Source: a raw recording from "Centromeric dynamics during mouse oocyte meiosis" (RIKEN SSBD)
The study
The collection holds confocal time-lapses of mouse oocytes in meiosis, on SUMO, PIAS ligases, Sgo2 and PP2A at centromeres, and on centromeric cohesion.

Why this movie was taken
It is one of several recordings of oocytes expressing mEGFP-PIAS1(dn), the dominant-negative C350S form of this SUMO ligase; others in the set express mEGFP-PIAS1 for comparison. It was not chosen for what it shows and may be uneventful. Left panel: fluorescence, a maximum projection of 10 planes 2.7 µm apart, so depth is lost; green is the fusion, magenta is H2B-mCherry (chromosomes). Right panel: transmitted light, middle plane only. The field is 30 µm wide at 0.094 µm per pixel. There are 105 frames about 9.46 min apart, from 0 to 983.3 min; the meiotic stage at the start is not recorded. Six frames are missing and black. Jumps of the whole field are probably the microscope re-centring. Images are smoothed, gamma 0.8, with one fixed contrast per channel for this movie alone, so a weak channel may show mostly background; bleaching is uncorrected.
Question the movie was meant to answer (inferred, not stated): where is the PIAS1(dn) fusion over time, and how do the chromosomes behave in an oocyte expressing it?

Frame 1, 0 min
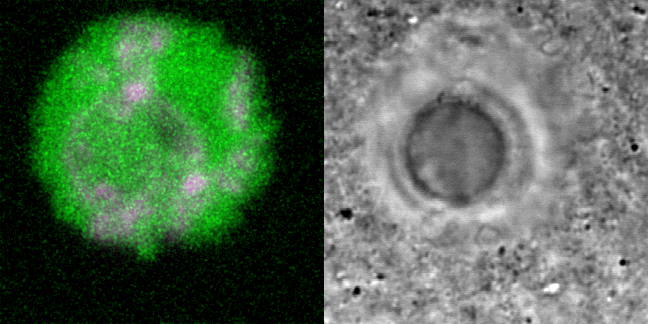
This is a mouse oocyte still arrested in prophase of meiosis I, with its germinal vesicle intact. Transmitted light shows the large round nucleolus-like body, about 9 µm across, inside a smooth nucleus surrounded by granular cytoplasm. mEGFP-PIAS1(dn) is concentrated throughout the nucleoplasm, roughly 22 µm wide, and is near background in the cytoplasm, so the nuclear envelope is still keeping the fusion in. The signal is weaker over the nucleolus-like body, which probably excludes much of the fusion; the projection adds nucleoplasm from above and below it. H2B-mCherry marks diffuse chromatin patches near the nucleolus-like body and the nuclear edge. Its few compact, brighter spots are probably clustered pericentromeric heterochromatin. No individual bivalents are condensed, and the fusion is not visibly enriched on the chromatin.

In normal maturation, CDK1 activation breaks down the envelope, the bivalents condense and align on a spindle, and separase cuts arm cohesin at anaphase I. Sgo2-PP2A protects centromeric cohesin so that sister chromatids stay paired until meiosis II. PIAS1 promotes SUMO transfer, and the C350S form should compete with the active ligase. The experiment therefore asks where this form goes once the nucleus opens, and whether the chromosomes still condense, align and segregate.

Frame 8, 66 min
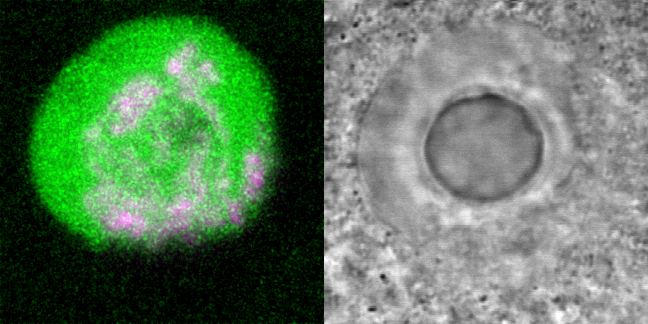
The oocyte is still in prophase arrest or late prophase: mEGFP-PIAS1(dn) fills the nucleoplasm and stays near background in the cytoplasm, so the envelope remains a barrier at 66 min. Chromatin, however, is being reorganised. H2B-mCherry gathers into brighter, better-defined masses from about 38 min, and between 57 and 66 min an elongated mass becomes distinct over the nucleolus-like body. This is probably early condensation ahead of envelope breakdown, although rising H2B-mCherry expression could add brightness. The fusion does not concentrate on these masses.

The ragged nuclear border becomes smoother by 47 min, while its chromatin-rich side is indented, then flattened. Cytoskeletal forces on the envelope could do this; rotation of the nucleus could contribute.

The nucleolus-like body persists. Its fluorescent outline was already about 12 µm wide at 0 min, so the earlier 9 µm was probably an off-centre section, and its wider transmitted-light profile now need not mean growth. A vacuole-like inclusion seen at 47–57 min may simply have left the plane.

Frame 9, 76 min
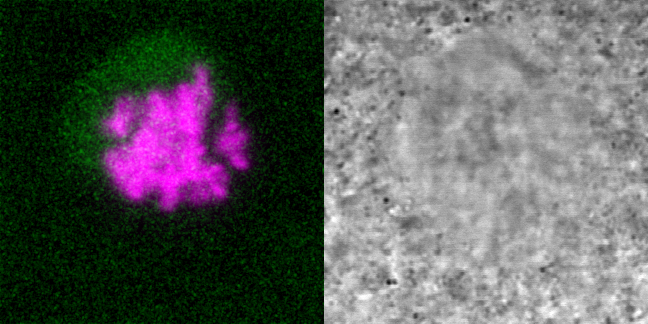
The oocyte has resumed meiosis: the nuclear envelope lost its barrier function between 66 and 76 min. mEGFP-PIAS1(dn) has fallen from a bright, sharply bounded nuclear pool to a faint haze, strongest beside the chromosomes on one side. That remnant is probably nucleoplasm still mixing outward. A nucleus about 22 µm wide emptying into a typical mouse oocyte of 70-80 µm would dilute the fusion roughly 30- to 50-fold, so dilution could explain most of the loss without degradation. The nucleolus-like body has disappeared from the transmitted-light plane, consistent with disassembly, while a granule-poor zone still marks the former nucleus.

The chromatin has condensed and gathered into a lobed mass about 13 µm across, with one chromosome group slightly apart. H2B-mCherry is far brighter, mainly through compaction, which supports the earlier reading of late prophase condensation. Individual bivalents are not resolved, and no clear fusion foci appear on them.

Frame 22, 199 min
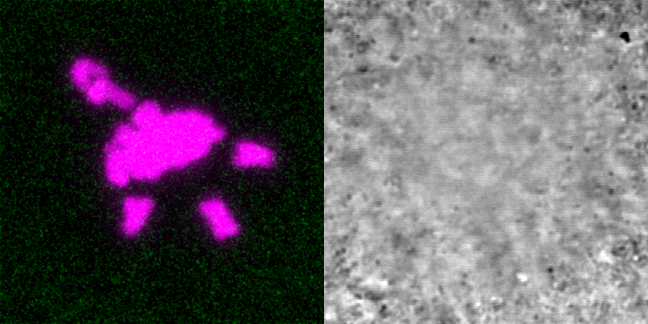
The oocyte has entered prometaphase I: a few of its chromosomes have moved away from a set that is still clustered, and none has aligned. Around the central mass, which still holds about three-quarters of the chromatin, bodies 3–4 µm long, probably single bivalents, moved outward mainly between 95 and 161 min; several then stayed about 7–9 µm from its centre. At least one near the mass rejoined it by 199 min, while a chain now extends toward the furthest outlier, which looks ring-shaped, as a bivalent with two chiasmata could.

In normal mouse oocytes, growing microtubules push chromosomes outward before kinetochore attachments bring them to the equator. This probably explains the partial spread here, although the spindle is unlabelled; the granule-poor zone fits organelle exclusion. Prometaphase I lasts hours, so clustered and unaligned bivalents now do not by themselves indicate a PIAS1(dn) effect.

The fusion haze was gone by 95 min, supporting mixing into the cytoplasm. No chromosomal enrichment is visible, though saturated H2B-mCherry could mask weak centromeric signal.

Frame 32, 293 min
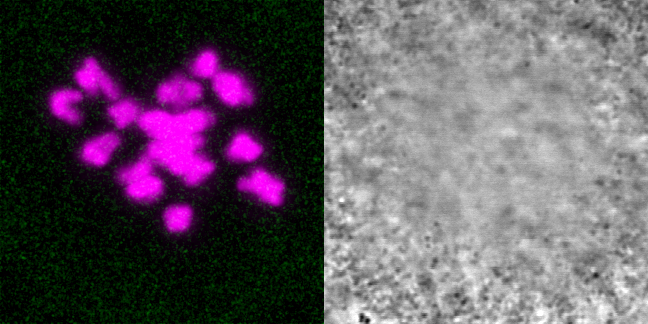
The oocyte remains in prometaphase I, and its clustered chromosomes are now becoming individual. Between 199 and 227 min the central mass stayed compact while one outlier drew back toward it. Lobes then loosened from about 246 min, and the clearest dispersal came between 274 and 293 min. About a dozen compact bodies, probably bivalents, now surround a core reduced from about 11 to 7 µm across.

Spindle microtubules probably drive this spread through pushing and early kinetochore attachments. The rosette could be chromosomes around a microtubule ball, or a broad equatorial belt seen end-on; the projection cannot separate these. The persistent granule-poor zone fits either. Chromosomes have not parted into two sets, so anaphase I has not begun, and an open-ring body fits homologs still joined by chiasmata.

mEGFP-PIAS1(dn) remains near background, with no visible chromosomal enrichment. Individualisation therefore proceeds in this oocyte; without a control its pace cannot be called delayed.

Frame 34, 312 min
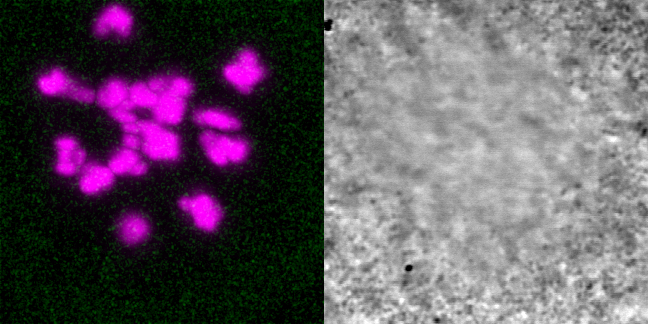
The oocyte is still in prometaphase I and its chromosomes keep dispersing. The central core, fused at 293 min, begins to break up by 303 min, and by 312 min it is a loose chain of bodies with a small gap inside. The outermost chromosomes also move apart: the chromosome set widens from about 17 to 22 µm along one axis but hardly changes across it.

Spindle microtubules, perhaps with chromosome-arm motors, probably drive this directional spread, as a bipolar axis begins to form or a broad array enlarges. An end-on belt should leave its centre relatively clear, so the bodies persisting there weaken that reading without excluding it.

One slender body about 4 µm long could be a bivalent under tension or simply one seen edge-on, while lobed bodies fit homologs still joined. No equatorial plate or separation into two sets is evident. mEGFP-PIAS1(dn) shows no chromosomal enrichment, so this oocyte is still individualising its bivalents, but whether its alignment is impaired cannot yet be judged.

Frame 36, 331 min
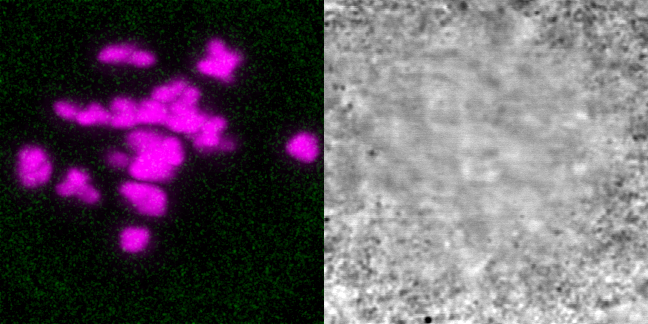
The oocyte remains in prometaphase I, and its chromosomes are being rearranged rather than aligned. Most of the change occurs by 321 min: the core's gap closes and a cleft divides it into a branched chain of bodies and a compact mass about 5 µm wide. By 331 min the chain spans about 16 µm. These unequal groups, with other chromosomes scattered around them, do not fit anaphase I.

One outer chromosome becomes heart-shaped to rod-like, about 5 µm long, and roughly parallel to the chain. This could be a bivalent stretched between opposing spindle poles, or one that has turned side-on. Another chromosome, probably from the nearby pair, ends up about 13 µm from the core, as if carried toward a pole or pushed outward.

That outlier accounts for most of the new widening, now across the axis of spread described at 312 min, so the earlier hint of a forming bipolar axis is weakened; spindle rotation is possible. mEGFP-PIAS1(dn) still shows no chromosomal enrichment.

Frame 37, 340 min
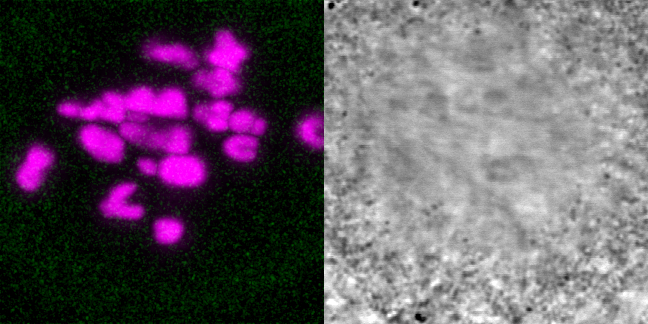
The oocyte remains in prometaphase I and is still freeing its bivalents from the core. The branched chain has broken: about 12 µm stays together, while a cluster of separate bodies now lies beyond a gap. The compact mass has also opened into several bodies, so it was probably a stack of bivalents overlapping in depth. Roughly 16–19 units can be told apart, close to the mouse's 20 bivalents. Allowing for overlap, this argues against widespread separation of homologs.

One newly clear V-shaped body, with arms about 3 µm long, could be homologs joined near one end; a ring-like one fits two chiasmata. Several peripheral chromosomes appear to shift 3–4 µm while the far outlier on one side stays put, so this is not field drift. Spindle forces probably move them individually, though identities are uncertain.

No equatorial plate has formed, and PIAS1(dn) shows no chromosomal enrichment. Individualisation continues, but alignment remains unresolved.

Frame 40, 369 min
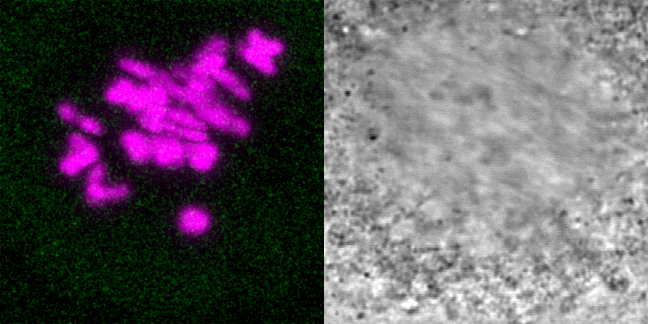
The oocyte is moving from individualising its bivalents to stretching them along one shared axis, probably because its spindle has become bipolar and homologous kinetochores are being pulled toward opposite poles. By 359 min several chromosomes are slender rods, and by 369 min most of the resolved rods in the centre, about 3–5 µm long, lie nearly parallel. Faint streaks in the granule-poor zone run the same way, consistent with unlabelled spindle fibres. Their shared direction makes a change of viewing angle alone a weaker explanation.

The chromosome set also draws together along that axis, from about 25 to 17 µm, while staying about 20 µm across it. The far outlier moves inward by 350 min and appears to join the group by 359 min, suggesting early congression toward a broad, slanted equatorial band.

Alignment is incomplete: V-shaped, cross-shaped and round bodies remain outside. One pair of small lobes along the axis could be a stretched bivalent or separated homologs. The chromosomes have not split into two sets. PIAS1(dn) shows no enrichment on them, but its faint cytoplasmic signal begins to rise, perhaps because more fusion is being made.

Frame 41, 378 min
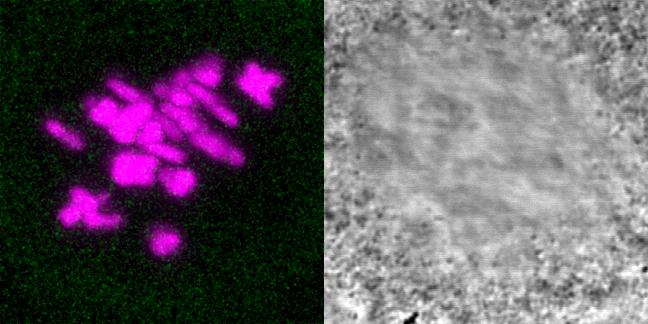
The oocyte remains in late prometaphase I and keeps its bivalents under tension along the shared spindle axis, without gathering them into a plate. Several rods still lie nearly parallel, the longest now about 5–6 µm, consistent with homologous kinetochores being pulled toward opposite poles. The pair of small lobes at the edge has become one continuous rod about 4.5 µm long, which favours a stretched bivalent over separated homologs.

Most chromosomes shift together by about 3 µm with the granule-poor zone, so this is bulk or field drift. The rods may also turn slightly, hinting at spindle rotation. Beyond that shared shift, one peripheral body moves about 2 µm onto the V-shaped one; they now overlap, perhaps only in depth. Two chunky bodies beside the rods likewise merge into one block in projection.

Cross-shaped and round outliers remain, so congression is incomplete. The homologs have not parted into two sets, and PIAS1(dn) still shows no chromosomal enrichment.

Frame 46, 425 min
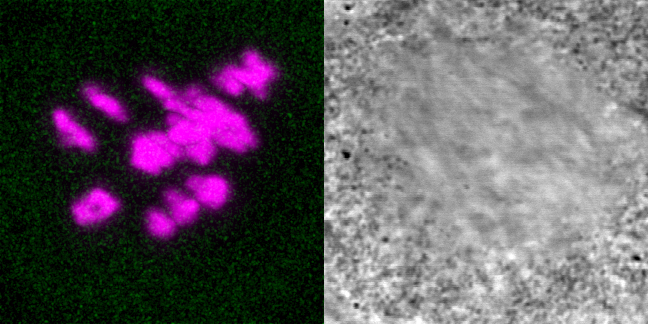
The oocyte is still in late prometaphase I: its spindle keeps pulling bivalents along one axis, but they are not settling at an equator. The set is shallowest along the axis at 388–397 min, about 15 µm. By 407 min rods project from both sides of it, and by 425 min clear gaps isolate two rods, each about 5 µm long, some 6–7 µm from the slanted central band. Three bodies lie off its other side. Attachments are probably still being made and corrected, letting bivalents slide along the axis; loss of cohesion seems less likely, since the isolated rods remain long and nearly aligned with the fibre-like streaks.

The V-shaped body separates from its neighbour by 388 min. The neighbour stays behind and by 416–425 min shows a small central hole, fitting a bivalent closed by two chiasmata.

By 425 min the set has deepened again to 17–18 µm along the axis, while its longest span hardly changes, so this second phase of congression was not sustained. Two full sets have not separated, and PIAS1(dn) remains unenriched. About six hours after envelope breakdown, poor alignment is notable, but attributing it to PIAS1(dn) needs a control.

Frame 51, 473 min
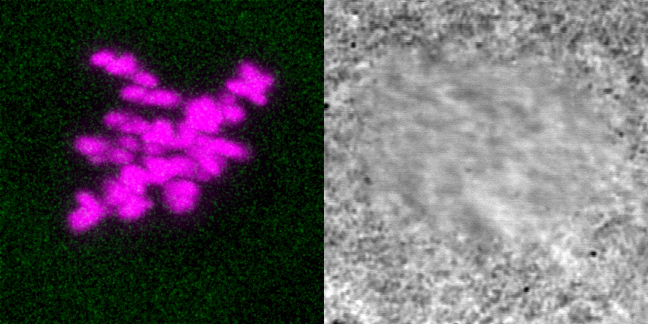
The oocyte is still in prometaphase I, but it is recovering strays while its spindle turns slightly: the parallel bivalents and the fibre-like streaks rotate the same way, on average by about 10–15°, as they would if the spindle turned as a unit. The three bodies off one side of the band close their gap by 444 min and stay joined to it. The two isolated rods also become linked to it, with smaller bodies between them and the band. Their recovery supports reversible attachment and congression over loss of cohesion.

Congression remains uneven. One rod detaches from the band's edge by 454 min, then becomes a beaded chain about 7 µm long. This could be an overstretched bivalent, overlapping chromosomes or prematurely separated homologs; the projection cannot decide. A cross-shaped body, which would fit a bivalent with one chiasma, stays at the opposite edge.

By 473 min the chromosomes form a looser but more continuous array of aligned rods rather than a tight plate. No two full sets have parted, and PIAS1(dn) remains unenriched on chromosomes.

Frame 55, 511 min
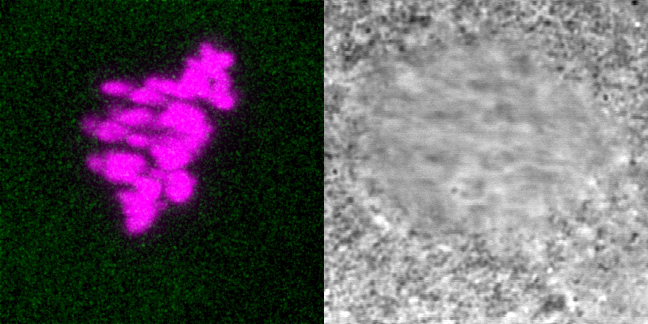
The oocyte is still in late prometaphase I, but its bivalents are now congressing: the set shortens along the spindle axis from about 18 to 14 µm, and is tightest around 501–511 min, while its extent across the axis stays near 18–19 µm. It lies near the middle of the granule-poor zone, as expected of a forming equatorial band.

The rods and fibre-like streaks turn by only about 5–10° more, so the axis is almost steady while this happens. The beaded chain falls into line with the other rods by 482 min and touches the band by 492 min, then overlaps it. This favours attached, stretched or overlapping bivalents, without excluding separated homologs. The outliers at both ends also join the band by 511 min, the cross-shaped one after gaps at 492 min, probably as attachments are corrected.

Alignment remains incomplete: dimmer rods project from one side of a dense mass, either lagging or belonging to a tilted belt at another depth. No anaphase separation or chromosomal enrichment of PIAS1(dn) is visible.

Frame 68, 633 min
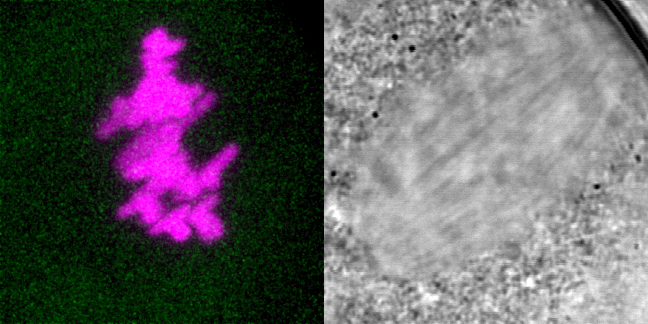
The oocyte is still in late prometaphase I, but its spindle has probably begun migrating toward the cortex, as mouse oocytes normally do with actin before polar body extrusion. The cell edge appears by 605–615 min and is close to one end of the elongated granule-poor zone by 633 min. Re-centring can move the view, but would not by itself bring the spindle closer to the edge. Rods and fibre-like streaks rotate together by about 45–50°, mostly after 567 min, and now point toward that edge.

The zone lengthens from about 23 to over 30 µm, suggesting spindle elongation or a more level spindle. Slender bivalents extend mainly from one side of the band until 567 min, then from both sides by 615 min, so the dimmer rods were probably attached rather than lagging. The band remains oblique and about 14 µm deep along the axis, without a tight plate or anaphase.

PIAS1(dn) remains unenriched on chromosomes, but the cytoplasmic signal climbs by nearly half in this interval, probably because more fusion is being made or retained. It stops at the cell edge, so it comes from the cell, although autofluorescence could contribute.

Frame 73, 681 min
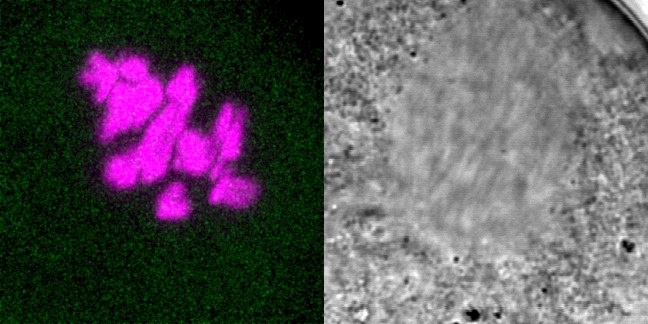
The oocyte is still in late prometaphase I: its spindle turns again while the bivalents resolve into separate units and take up a more equator-like arrangement. The rods and fibre-like streaks rotate together by about 25°, and the chromosome band, oblique at 633 min, now lies nearly perpendicular to them. It remains about 13–14 µm deep along the axis, so no tight plate has formed.

Gaps open progressively between parallel rods, probably because spindle rotation exposes bivalents that overlapped before. One heart-shaped body about 3 µm long separates from the band by 662 min and remains a nearby outlier, suggesting incomplete congression. The longest continuous body, over 10 µm, is more likely overlapping bivalents than one stretched pair.

The granule-poor zone shortens from over 30 to about 22 µm, and granular cytoplasm reappears beside the cortex. The spindle may have tilted, shortened or shifted, so the cortical migration inferred at 633 min was not clearly sustained. Anaphase has not begun, and PIAS1(dn) remains unenriched on chromosomes.

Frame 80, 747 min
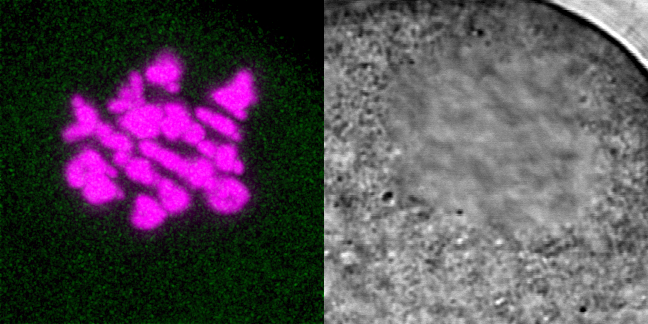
The oocyte is still in late prometaphase I, and its spindle axis has swung by roughly 85–90° without producing a plate. Parallel bivalents and fibre-like streaks turn progressively, fastest after 719 min, so the axis changes from pointing at the nearby cortex to lying almost along it. The set nonetheless lies about 1–2 µm nearer the cell edge than at 681 min, so a slow approach to the cortex may continue while the axis turns.

This was not a simple rigid in-plane rotation: a ring-shaped body, probably a bivalent with two chiasmata, stays on the same side of the set while the rods turn. Acentrosomal spindle poles may be reorganising, or the spindle may be tumbling in depth, so a spindle turning simply as a unit is less secure.

The set loosens from about 13–14 to 18 µm along the axis, mainly after 719 min, undoing some congression. Scattered outliers and a continuous middle argue against anaphase. About 11 hours after envelope breakdown, when many mouse oocytes have reached anaphase I, this delay could reflect checkpoint activity, PIAS1(dn) or imaging stress. The fusion remains unenriched on chromosomes.

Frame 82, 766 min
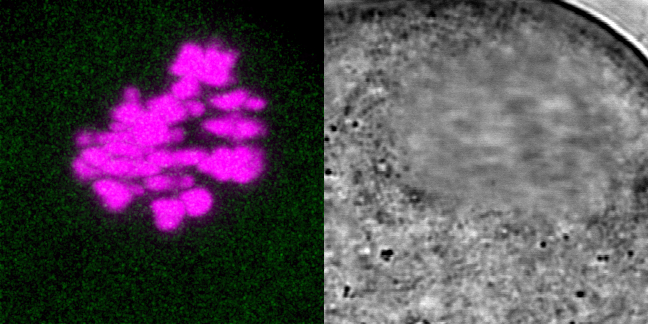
The oocyte is still in late prometaphase I: its spindle axis keeps turning, but its bivalents do not congress. The parallel rods turn by about 30–35° and the fibre-like streaks by about 20°, roughly half of it by 756 min, so the axis no longer lies along the nearby cortex but obliquely to it. The ring-shaped body now moves the same way as the rods, softening the contrast drawn at 747 min. Two bodies at the lateral edge nonetheless close from about 7 to 2–3 µm, which rigid in-plane rotation cannot explain; chromosome movement or tilting in depth could.

The set remains about 18 µm deep along the axis, so no plate forms. By 756 min a gap sets several short rods apart from the larger mass, and it persists. These could be bivalents sliding poleward on unstable attachments, or some homologs separating early. The unequal groups and the long chromatin bridge between them argue against a complete anaphase I. PIAS1(dn) remains unenriched on chromosomes.

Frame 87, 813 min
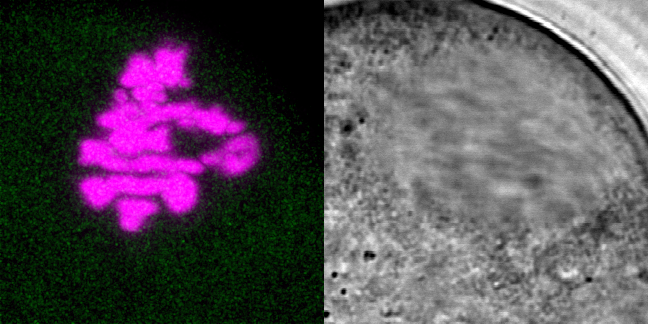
The oocyte is still in late prometaphase I. Its spindle axis has largely stopped turning, and its bivalents are being sorted along that axis without forming a plate. Rods and fibre-like streaks change direction by about 10° or less in 47 min, against 20–35° in the previous 19 min.

The short rods set apart at 766 min approach the main mass by 794 min and look continuous with it by 813 min. This favours bivalents sliding on correctable attachments over homologs separating early, though overlap in depth could close the gap. Meanwhile, the ring-shaped body, clear by 794 min, stands off on the same poleward side, linked only by a thin strand by 813 min. Its intact ring suggests a misaligned bivalent.

Two bars about 11 µm long, one dumbbell-like, more likely combine several bivalents, but extreme stretching or separated homologs remain possible. Two full sets have not parted. The set moves about 1–2 µm closer to the cortex, with its nearest chromosome now about 3 µm from the visible cell edge, so the spindle is approaching the cortex without an aligned plate. PIAS1(dn) remains unenriched on chromosomes.

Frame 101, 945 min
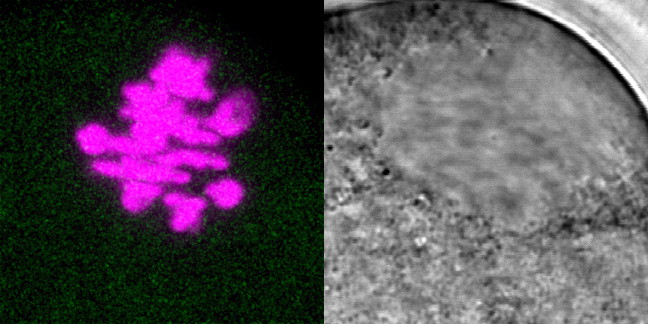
The oocyte remains in late prometaphase I. Its spindle axis is now stable, yet its bivalents still shift along it without forming a plate. Rods and fibre-like streaks keep nearly the same direction for 132 min, and the set stays about 16–17 µm deep along the axis. Axis rotation therefore cannot be the only obstacle to alignment; unstable or poorly balanced kinetochore attachments are probable.

The ring-shaped bivalent is cut off by 832 min, linked by a rod at 879 min, and close against the mass by 945 min, a modest inward move. One bar reaches nearly 15 µm at 879 min, then shortens, and a round body about 3.5 µm wide stands clear of the rods by 945 min. This supports a composite of several bivalents, although a prematurely separated homolog is possible.

About 14.5 hours after envelope breakdown, the persistent ring and lack of two sets suggest that separase has not broadly cut arm cohesin. Checkpoint activity could explain this; a PIAS1(dn) effect remains unproven. The fusion is still unenriched on chromosomes.

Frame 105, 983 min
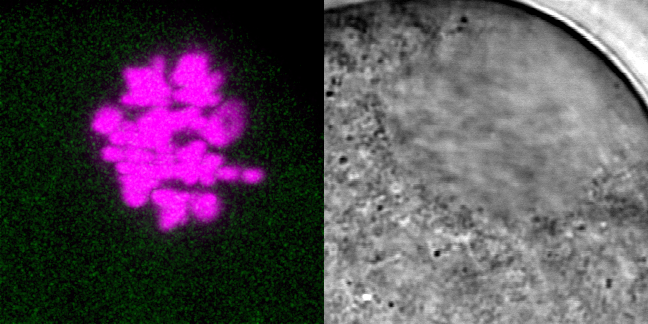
The oocyte ends the recording still in late prometaphase I. Its spindle partly gathers its bivalents but forms no plate. The axis stays stable, and apart from one projecting rod the set shortens along it from about 16–17 to 14 µm. Bodies at both poleward edges move inward: the ring-shaped bivalent, its hole clear again at 974 min, becomes continuous with the mass, and the round body closes its gap with a neighbour. Congression is therefore still possible.

In the opposite direction, a thin beaded rod extends about 3–4 µm beyond the mass from 964 min. The long bar's other end withdraws about 2 µm by 983 min while the rod stays out, further supporting a composite of several bivalents. A deepening cleft divides one flank, but its halves hardly move apart, so this need not be homolog separation.

About 15 hours after envelope breakdown, neither anaphase I nor a polar body is visible. Sustained checkpoint activity probably holds separase off. PIAS1(dn), never visibly enriched on chromosomes, is unlikely to be the sole cause, because two other oocytes expressing it entered anaphase I about 6.5–7 hours after envelope breakdown.

